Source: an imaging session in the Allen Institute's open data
# Inhibitory cells in upper visual cortex grow more active the longer a mouse goes unrewarded

The mouse in this session was impatient. It earned water by noticing when a flashing picture changed, but it often licked too soon, and every early lick put off the next change. Rewards therefore came 7 to 111 seconds apart, and the long waits exposed something in its primary visual cortex. About half of the inhibitory cells, most of them near the surface, grew more active as a wait went on. Their mean signal rose from 13% to 25% above baseline in a minute, although the same picture kept flashing and the mouse kept the same average pace. Stopping to drink a reward sent them back down. A new picture without water did not.

These were largely the cells that also rise when a picture fails to appear on time, a response often described as expectation or surprise. Here that response looks like the first second of a return to the higher level they keep on a blank screen. Familiar pictures hold these cells below that level for a fraction of a second at a time, and after a reward they stay lower still for tens of seconds.

## The circuit and the experiment

Cortical inhibitory neurons come in several families. Parvalbumin (PV) cells inhibit the bodies of excitatory neurons, and somatostatin (SST) cells inhibit their dendrites. Vasoactive intestinal peptide (VIP) cells mainly inhibit SST cells, which inhibit them in return. Layer 1, at the surface, has further types of its own. In this adult male mouse all these families were targeted with the calcium indicator jGCaMP8s, so any assignment of a cell to a family is a guess.

The recording followed 456 cell bodies for 75 minutes, about 11 times a second. They lay in eight planes, each 400 µm wide, from 40 to 310 µm deep, which spans roughly layers 1 to 3. Activity is given as percent fluorescence above baseline (ΔF/F), and differences as percentage points.

One of eight natural images, familiar from training, appeared for 250 ms every 750 ms, with grey in between. The image repeated until it changed, and 162 flashes were left out without warning. Five minutes of grey screen came before and after the hour-long task, and a natural film ended the session. The mouse caught 136 of 157 changes (87%) and licked at 6 of 23 sham changes (26%), but it spoiled 80% of all trials by licking early. It ran for 79% of the task.

## Gap cells lie above flash cells

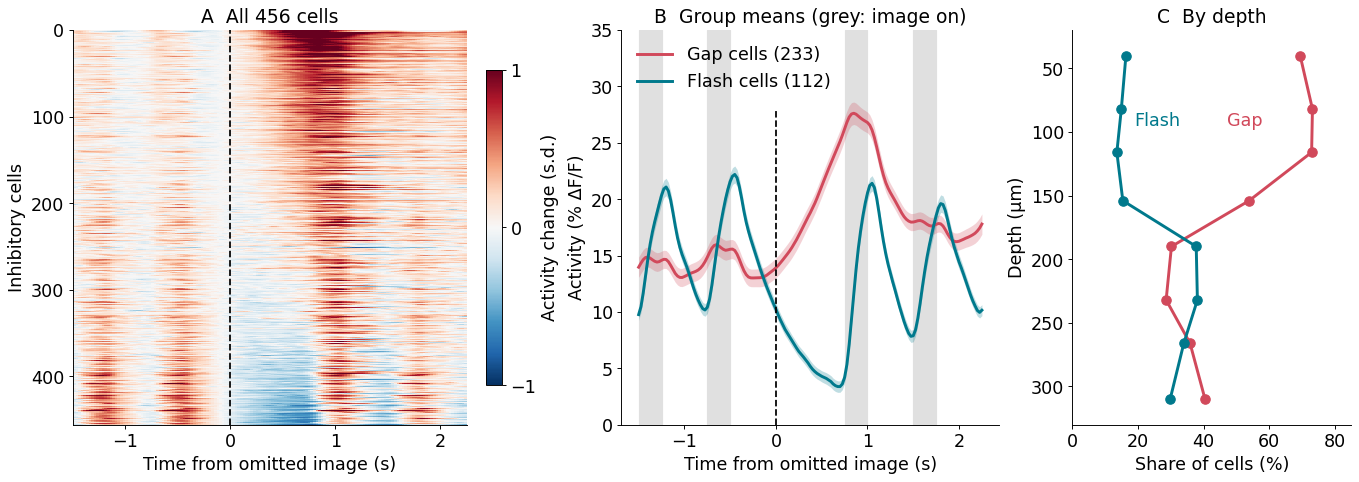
When an image was omitted, 233 cells (51%) became more active, by 10 points on average. I call them gap cells. Another 112 (25%), the flash cells, were driven by the images and faded when one was missing. They began to respond within about 50 ms of image onset. The remaining 111 were mostly weaker versions of flash cells. The groups are two ends of a continuum, but a cell's place on it was stable: omission responses in the two halves of the task correlated at 0.90.

Gap cells made up 72% of the cells at 40–116 µm and only 33% at 190–310 µm. Flash cells went the other way, from 15% to 35%. Inhibitory cells at the top of this cortex thus mostly build up between pictures, while a tenth of a millimetre lower many more follow the pictures themselves. Their axons may act at other depths.

VIP cells are known to be suppressed by familiar images and to ramp up during omissions in this task (Garrett et al., 2020, eLife), so many gap cells are probably VIP cells. However, gap cells were also 69% of the cells at 40 µm, in layer 1, where VIP cells are normally a minority. Other superficial types probably behave the same way. Flash cells are likely a mixture of PV and SST cells.

## Gap cells climb between rewards

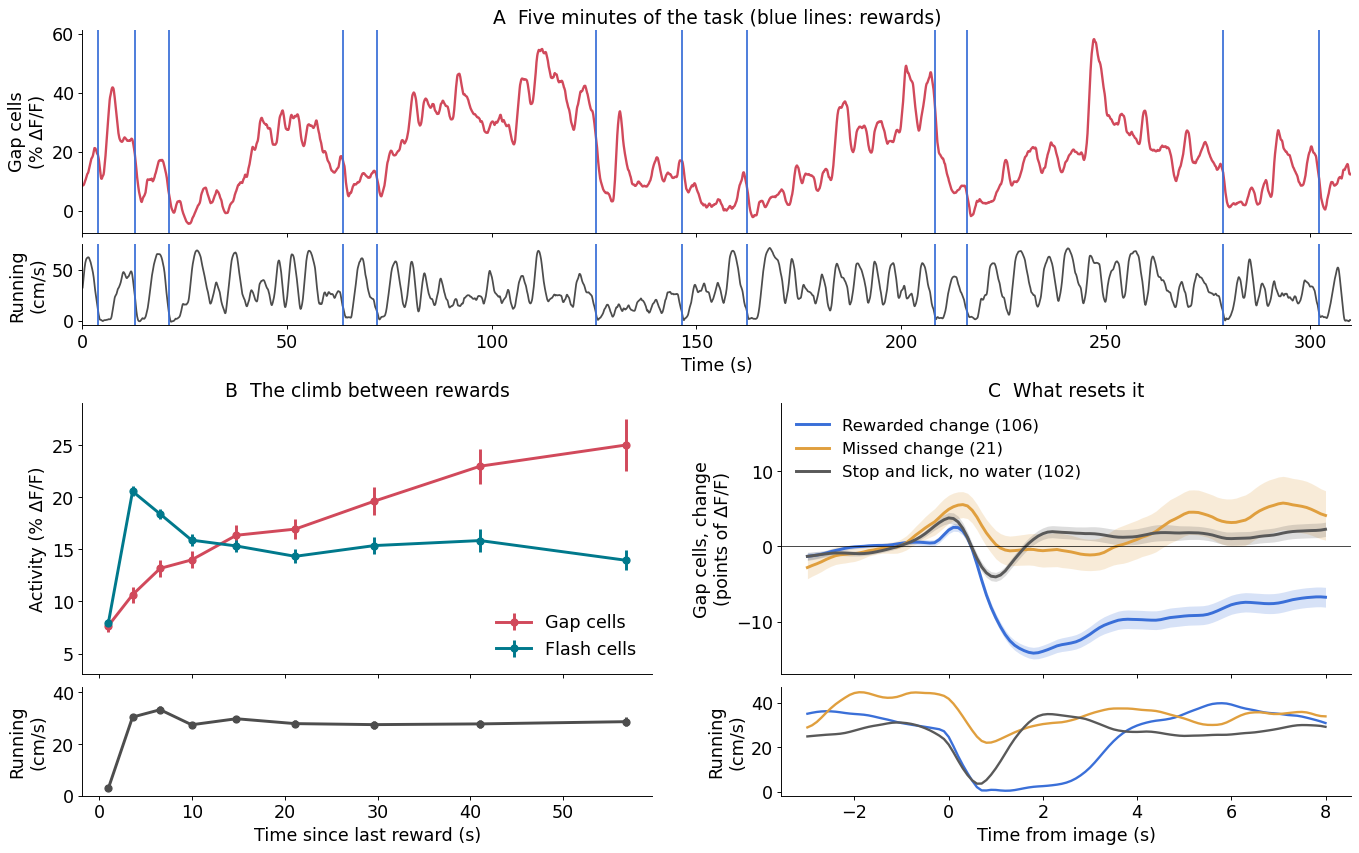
Gap cells averaged 13% ΔF/F at 5–8 s after a reward, 20% at around 30 s, and 25% at around a minute (panel B). Flash cells rebounded within 5 s and then settled near 15%. Running stayed near 28 cm/s from 10 s onward. The climb also occurred within single waits. In 28 of the 35 longest, gap cells were more active at 30–45 s than at 5–12 s, and the mean went from 12% to 22%.

With running, recent licks, image identity and slow drift allowed for, 82% of gap cells climbed significantly, against 14% of flash cells. The gap cells' mean activity correlated with the logarithm of the wait at 0.41, and never beyond 0.18 when reward timing was shifted artificially. The more a cell rose in an omission, the more it climbed during a wait (rank correlation 0.70), and this held at every depth. The climb was about four times larger in the cell bodies than in the tissue around them, so stray light from neighbouring fibres does not explain it.

The cells make a poor clock, though. Single waits contained surges and plateaus (panel A), and the whole population predicted only 35% of the variation in elapsed time on held-out stretches. Recent running and licking predicted 7%. Nor did the climb visibly help the mouse, since gap cells were no more active before caught changes than before missed ones.

The gap cells also wandered together. Beyond what images, movement and waiting explained, pairs of them correlated at 0.25, against 0.11 for pairs of flash cells. Distance hardly mattered: the figure was 0.27 for cells less than 50 µm apart sideways and 0.24 for cells more than 300 µm apart.

That pattern suggests one input broadcast to the whole patch. My guess is a slow change in arousal or motivation, carried by acetylcholine, noradrenaline or feedback from frontal cortex. Input to the mouse cingulate cortex is known to build across unrewarded cues (Regalado et al., 2024, eLife). No pupil or eye measurements were available here, so ordinary arousal remains a full candidate.

## Stopping to drink quiets most cells and resets the climb

While the mouse drank, 1.5–3 s after a caught change, 82% of all cells were less active than before, and the population mean fell from 17% to 6% ΔF/F. Much of this probably reflects stopping, though the surrounding tissue dimmed too, so brain movement or blood flow may add to it. The fall was deepest at 232–266 µm, where cells followed running speed most closely (mean correlation about 0.3, against 0.1 or less in the top three planes). Only 15 cells rose convincingly during drinking, and 13 of those generally favoured slow running or rest.

What set the gap cells apart was that they stayed down (panel C above). By 4–8 s after a rewarded change the mouse was running as fast as before, and flash cells had more than recovered. Gap cells were still 8.3 points below their earlier level (95% interval 5.8 to 10.8), and about 7 points below once the pictures before and after the change were allowed for.

Two natural controls narrow down the cause. After the 21 missed changes, which brought a new picture but no water, gap cells were 3.7 points higher, a difference indistinguishable from zero. After 102 brief stops to lick a dry spout, they dipped for a second and ended 1.3 points higher. Longer unrewarded stops were rare and began with the gap cells already near 6% ΔF/F, so they cannot show what a long halt alone would do.

The reset therefore goes with reward, but the water cannot be separated from the three seconds of standing and licking that accompany it. Allowing for the full history of licks, drinking included, halves the correlation with waiting to 0.21. Time since the picture changed may also account for part of the climb, through slow adaptation to the repeated image.

Reward activates most VIP cells across the cortex in mice first learning an auditory task (Szadai et al., 2022, eLife). No such burst appeared here. In the first 0.8 s after water arrived, 218 gap cells were below their level before the change and 6 were above it. That early fall began as the mouse braked, before the water came, and three quarters of gap cells also fell at dry stops. The halt may thus mask any excitation, or a well-predicted reward may no longer excite these cells.

## The omission response looks like the start of a much larger rise

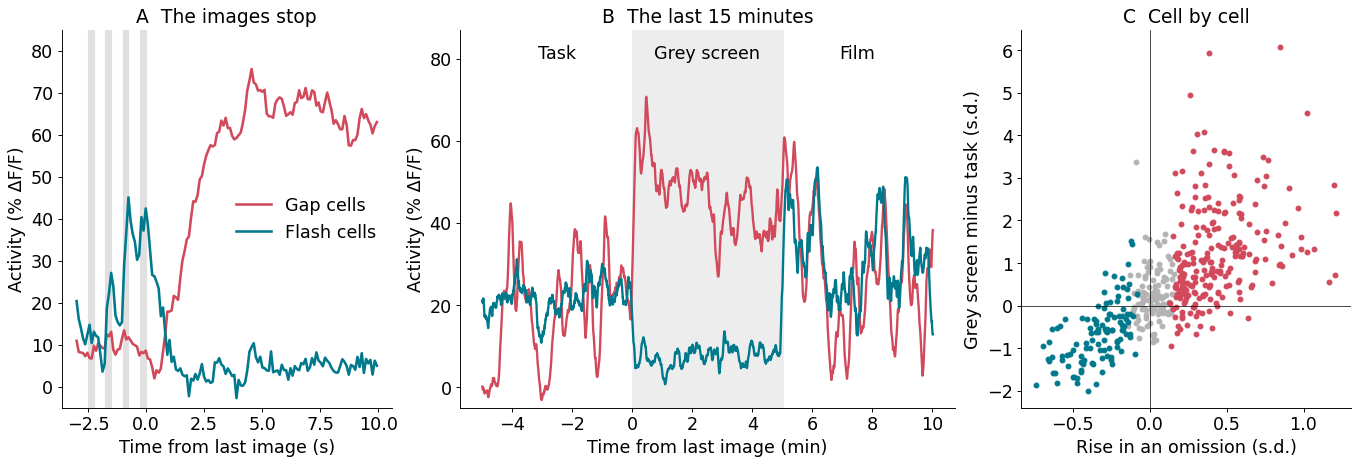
Gap cells gave no sudden response at the moment an image was due. They had begun rising about 0.2 s earlier, as they did in every grey interval, and they simply carried on until the next image came.

The end of the task showed where that rise can lead. In this one endless omission, gap cells went from under 10% to about 60% ΔF/F in three seconds, roughly five times the rise seen in an ordinary omission. The last reward had come only three seconds before the images stopped, so losing the pictures far outweighed it. The cells stayed high for five minutes. At matched running speed they averaged 51% on the grey screen, against 22% in the last five minutes of the task. Flash cells fell from about 25% to 7%.

A cell's response to a single missing flash predicted its sustained preference for grey over the task (correlation 0.68, panel C). It did so equally well for the grey screen before the task (0.67), when no image had yet been shown that session and none could be missed. The level on grey was not fixed, however. Gap cells averaged only 29% in the two minutes before the task, against 14% in its first five minutes.

The simplest mechanism is release from suppression. Each familiar flash would recruit cells, perhaps SST cells, that inhibit the gap cells, which then recover over seconds. This agrees with evidence from passive mice that such ramps reflect relaxation after a stimulus rather than prediction (Huang et al., 2026, Science Advances).

A fixed seesaw between the two groups is too simple. Their unexplained fluctuations were weakly positively correlated (0.08), and when the mouse ran during the film both groups were high at once, near 46% ΔF/F. But it stood still for most of the film, and then gap cells averaged 20%, half their level when it stood before the grey screen. How far visual input holds them down thus seems to depend on both the stimulus and the animal's state.

The omission response also depended on what the mouse was doing. It measured 12 points in 117 omissions during running, and only 2 points in 32 omissions when the mouse stood still, nearly always licking and mostly drinking. Stillness alone is unlikely to be the cause, because gap cells held 40% ΔF/F when the mouse stood on the final grey screen. The rise during running was the same size early and late in a wait (11.5 and 11.7 points). The fast and slow signals therefore appear to add, as two separate inputs to the same cells would.

## The cells register changes that the mouse misses

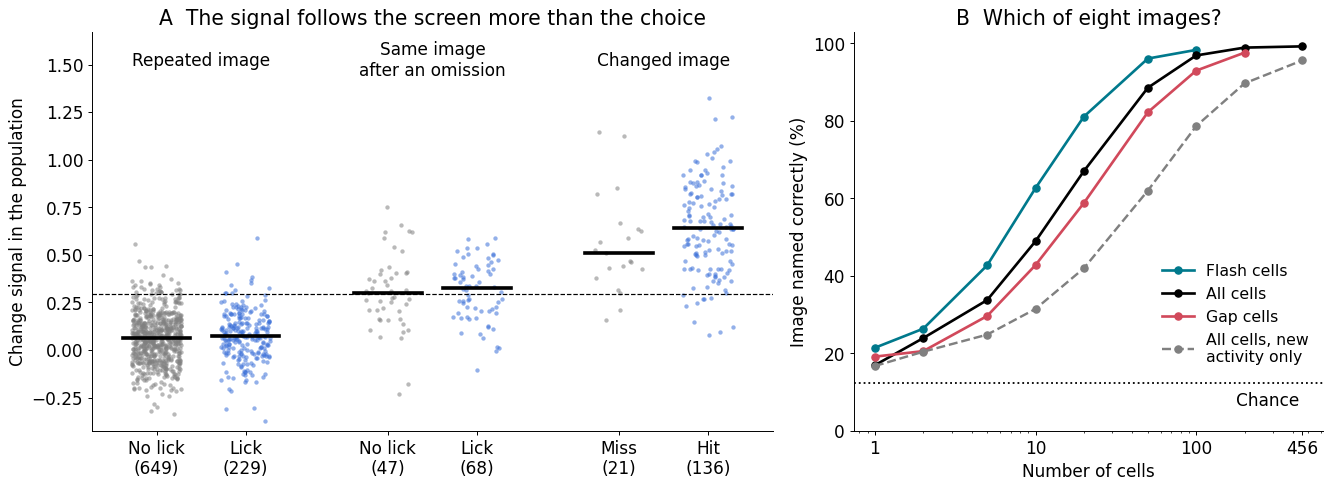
A changed image drew a larger response than a repeat in 341 cells (75%), and a smaller one in only 4. Flash cells nearly doubled their response, from 6.6 to 12.2 points. Gap cells, which barely moved for a repeat, went from 1.1 to 5.5.

Panel A shows a weighted sum of the cells' responses that separates changes from repeats, scored on held-out flashes. The dashed line is a level that only 5% of repeats exceed. The population crossed it on 126 of 136 caught changes and on 19 of 21 missed ones. It crossed on just 5% of the repeats at which the mouse licked in error. The mouse braked about as hard on those false alarms as on misses, so braking does not produce the signal.

The signal was modestly weaker on misses than on hits, and on 7 of the misses the mouse licked about three quarters of a second after the change, just too late for water. Most of these errors therefore seem to arise in the decision or its timing, after this part of the cortex has correctly reported the screen.

Omissions fooled the mouse, and partly the cells. When the same image came back after a gap, the mouse licked 59% of the time, against 20% for ordinary repeats (26% for those in panel A, which follow three seconds without a lick). It licked at only 11% of the gaps themselves. The population signal on these returns was about half that for a true change, and crossed the line on 53% of them.

Short-term synaptic depression is a known explanation for such errors (Hu et al., 2021, PLoS Computational Biology). Synapses weakened by repetition recover during the gap, so the old image arrives looking partly new. Two observations limit the support this session gives it. The signal did not predict which returns drew a lick. And flash cells reached no higher a peak after a gap. They started from lower down, so calcium decay explains much of their apparent boost.

## Almost no cell is silent, and most tell the pictures apart

Only 3 of the 456 cells showed no detectable response to images, changes or omissions, and two of those followed the film. In all, 94% responded repeatably to the film, and 82% distinguished among the eight images. These shares may be high, because active cells are easier to find and thousands of flashes reveal very small effects.

Each picture, as it repeated, held a cell at a characteristic level. Image identity explained about 13% of the flash-to-flash variation in that level in an upper cell, and 17% in a deeper one. A typical cell kept its preferences from the first half of the task to the second (correlation 0.8).

A few dozen cells could therefore name the picture (panel B). From their levels during one repeated flash, 10 random cells were right 49% of the time, 100 cells 97%, and all cells 99%, where chance is 12.5%. Ten flash cells reached 63%, and ten gap cells 43%. These levels include calcium left by earlier flashes of the same picture. Activity newly arising within 0.3 s of a flash gave 32% with 10 cells, 79% with 100 and 96% with all.

The gap cells shared a favourite. About 60% were most active during the same picture, which held the group at 28% ΔF/F against 16% for the other seven, a difference as large as a minute's wait. It could even override the reset: after the 16 rewarded changes to this picture, gap cells rose by 8 points. My guess is that it only weakly drives the cells that suppress them in this patch.

The same cells carried other facts too. Ten cells ranked a change above a repeat 80% of the time, 50 cells 91%, and all cells 99%. Twenty cells tracked running speed with a correlation of 0.70, and all cells reached 0.85. Inhibitory cells are thought to pool many differently tuned excitatory neighbours, which would favour such shared signals. Here any pooling still leaves clear preferences among the pictures.

## What this session can and cannot say

This is one patch of cortex in one mouse on one day. The focus drifted by 4–11 µm, which makes comparisons between distant parts of the session less secure than the repeated climbs and resets. The field also slid sideways, and 113 further cell bodies near its edges were left out because many there faded in or out. Cells lying above one another in different planes showed little sign of being duplicates. The upper and lower four planes were imaged with different beams, which could sharpen the apparent step with depth.

Within those limits, the session shows that the deeper inhibitory cells say somewhat more about what is on the screen and how fast the animal runs. The upper ones say more about how long it has been since a picture or a reward. If the gap cells are mostly VIP cells, their climb would gradually lift inhibition from excitatory dendrites during a fruitless wait, and success would restore it. If many are layer 1 cells that inhibit those dendrites directly, the effect could be the reverse. Identifying these cells by their genes, and giving water at random times while watching the pupil, would help to decide both what they are and what they follow.

